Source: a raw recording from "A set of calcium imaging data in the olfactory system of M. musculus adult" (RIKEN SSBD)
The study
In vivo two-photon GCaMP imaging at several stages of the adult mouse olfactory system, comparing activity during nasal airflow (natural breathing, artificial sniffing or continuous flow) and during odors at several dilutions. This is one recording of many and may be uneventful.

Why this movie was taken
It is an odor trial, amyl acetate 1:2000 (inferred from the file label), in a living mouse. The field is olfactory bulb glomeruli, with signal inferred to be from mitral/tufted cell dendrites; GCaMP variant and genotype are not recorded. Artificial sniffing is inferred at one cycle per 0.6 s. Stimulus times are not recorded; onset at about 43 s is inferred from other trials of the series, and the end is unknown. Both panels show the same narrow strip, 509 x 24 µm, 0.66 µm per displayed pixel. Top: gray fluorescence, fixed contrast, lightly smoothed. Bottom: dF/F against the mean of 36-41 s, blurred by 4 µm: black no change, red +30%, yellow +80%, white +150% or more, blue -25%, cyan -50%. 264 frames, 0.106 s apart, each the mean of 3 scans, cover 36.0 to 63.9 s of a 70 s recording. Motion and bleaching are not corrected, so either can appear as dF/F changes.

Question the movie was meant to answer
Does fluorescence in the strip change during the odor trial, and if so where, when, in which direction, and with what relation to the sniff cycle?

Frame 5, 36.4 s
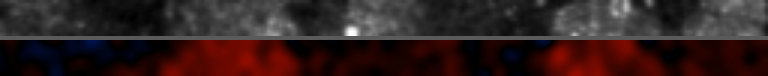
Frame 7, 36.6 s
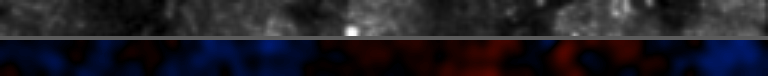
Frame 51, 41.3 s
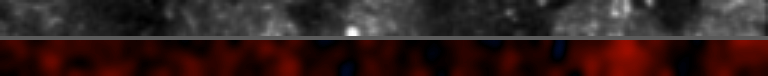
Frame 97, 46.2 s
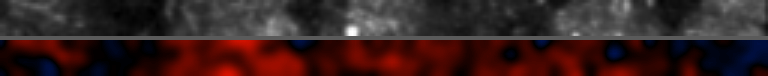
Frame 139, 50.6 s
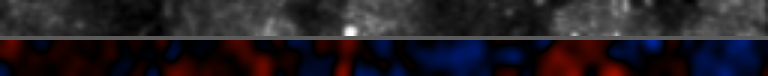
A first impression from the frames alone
Excitation passes from one glomerulus to another over about three sniffs. The large glomerulus fires mainly on one sniff, near +84% at 43.7 s. It stalls on the next sniff and is near +8% by 44.6 s. The glomerulus before the spot does the reverse: it gains about 22% on the first sniff and reaches its maximum, about 36%, near 44.8 s, just after the large one collapses. At 44.0 s only the large one is bright, and at 44.7 s mainly the other. One shared odor or flow pulse would not by itself give opposite sniff-to-sniff trends. Inference: fast adaptation or presynaptic inhibition in one channel and slow build-up in the other, possibly helped by release from lateral inhibition as the strong glomerulus falls silent. Different receptor affinities or saturation are simpler rivals.

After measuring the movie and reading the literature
Two glomeruli adapt differently to the same odor
When an odor apparently arrived in one recording, two neighboring odor-processing units in a mouse brain switched on during the same sniff; one faded over about two sniffs while the other grew modestly and lasted for seconds, and nothing measured favors activity being handed from one to the other.

Two tests that would settle the mechanism could not be run: repeats of this odor, and silencing or input imaging of either glomerulus. What follows rests on one odor trial and two glomeruli.

The sequence of brightness is real. The large glomerulus (GL) jumps on the first odorized sniff to +85% on the displayed scale at 43.74 s, adds little on the next, and is near +8% by 44.6 s. The glomerulus before the bright spot (G1), which already follows every 0.6 s sniff, peaks at about +22, +31 and +35% on three successive sniffs, then declines over seconds. Growth appears in 4 of 4 sub-strips of G1 and exceeds baseline variation (steps +14.4 and +6.6, SD 2.1). Motion, repeated frames and saturation do not explain it. Sampling about 5.7 averaged frames per sniff can shift a peak by about 3 points, less than the growth.

That excitation passes from one to the other is not supported. Both start on the same sniff. About two thirds of G1's later gain comes on sniff 2, when GL still averages +71. Estimated drive to G1 is greatest on sniff 2 for 9 of 12 assumed decay times, earlier for 2 and later for 1. G1's sniff-locked modulation does not grow; the level between sniffs does. When GL falls at 55.5-58 s, G1 falls too, though the stimulus may be ending. In undisturbed sniffs the two vary together. In the one other movie, an airflow increase in the same field, both rise together and G1 peaks while GL is near +100%; the sequence is in 0 of 1.

Some measurements go the other way. G1's last gain, on sniff 3, coincides with GL's main fall, and 0 of 6 regions show such a gain in airflow. G2 and the dim region are low during GL's burst, but their dip began earlier. A small disinhibitory part is not excluded.

The best explanation, about 70%, is separate channels: strong input that adapts within a sniff in one, and weaker sustained input, with accumulation and slightly greater drive on sniff 2, in the other. Accumulation alone is not enough for decay times of 0.15-0.5 s. Whether GL's fall arises in the nose or the bulb is untested.

This is known in kind. PMC8059884, opened, reports adapting and facilitating glomeruli in one field for one odor, already present in glutamate input. PMC8578712 finds modest bulb contributions. What is new is only this example. The source paper could not be read.

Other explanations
1. Release of G1 from lateral inhibition by GL, about 7%. The needed test, silencing GL, cannot be run. For: G1's last gain, on sniff 3, coincides with GL's main fall (cycle excess 71 to 16) and has no counterpart in the airflow movie. G2 and the dim region are also low during the burst and recover after it. Against: about 14 of the 21 points gained after sniff 1 come on sniff 2, when GL averages +71. G1's drive on sniff 3 is below that on sniff 2 in 11 of 12 assumed decay times tested or lower by the same sign in all listed values. When GL drops from +2.3 to -24.6 at 55.5-58 s, G1 falls too, from +8.2 to -3.0, although the stimulus may be ending. In airflow, G1 peaks at +66 to +68% while GL is at +97 to +116%. Outside the response the two vary together (r 0.69 and 0.46), although shared drive could hide inhibition.

2. Delayed full odor arrival plus accumulation alone, about 10%. It fits G1's sniff 2 growth but not GL's fall on the same pulse.

3. GL's fall due to inhibition within the bulb, not receptor adaptation: not separable here; this is a version of the best explanation.

4. Indicator saturation: about 2%; GL stays at +95 to +116% for three sniffs in airflow.

5. Artefact of motion, bleaching, display or averaging: about 2%.

6. Airflow step at odor switching: about 5%; R and G2, which rise with airflow, do not rise at odor onset.

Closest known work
Nearest, opened: PMC8059884 (passages; Moran et al. 2021). Two-photon glutamate imaging on mitral/tufted dendrites. Successive inhalations give facilitating, adapting and suppressive responses. The Fig 5E caption says that in one field the most sensitive glomerulus adapts more at high concentration while others show facilitating responses. Calcium and glutamate patterns correlate (r 0.87 and 0.90). Same: opposite trends across sniffs in one field for one odor. Different: glutamate, ethyl tiglate in awake mice for that panel, averages of eight presentations. Left as new: only this pair, odor and indicator.

PMC8578712 (opened, passages): blocking multisynaptic excitation modestly alters adaptation and facilitation across inhalations, generally less adaptation or more facilitation; so bulb circuits contribute somewhat, which counts a little against a purely peripheral account.

PMC4585128 (opened, passages): glomerular habituation after 30 s of odor attributed to peripheral adaptation.

PMC6597857 (opened, passages): artificial inhalation at 0.25 Hz, so no sniff-to-sniff test.

PMC6397952 (opened, passages): mitral/tufted spikes sensitive to concentration change between sniffs.

PMC6367436 (abstract only): strong lateral inhibition scarce.

No hand-off between two glomeruli was found in what was read.

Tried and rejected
Motion: sub-pixel shifts only; a first attempt failed on a function argument and was rerun.

Display scaling: both panels agree in shape; absolute dF/F differs because of gamma and offset.

Averaging and sampling: each frame is a mean of 3 scans, giving about 5.7 frames per sniff. Sampling phase alone can shift G1's peak by 3.1 points and the trough-to-peak step by 11.5. The peak growth (18 and 8) exceeds this. The trough-to-peak trend of 68, 56, 51, 45 is only partly outside it, so it was replaced by a harmonic fit (59, 54, 52, 49), whose sniff-to-sniff decline is small. Spatial averaging over 80 µm cannot mix GL and G1, which are about 265 px apart.

Noise in the sniff 1-2 growth: rejected.

Suppression of G2 and the dim region by GL: not accepted, because their dip starts before the odor response (42.8 s), although it continues through it.

Indicator decay from G1's own cycles gave no usable value; a range was used.

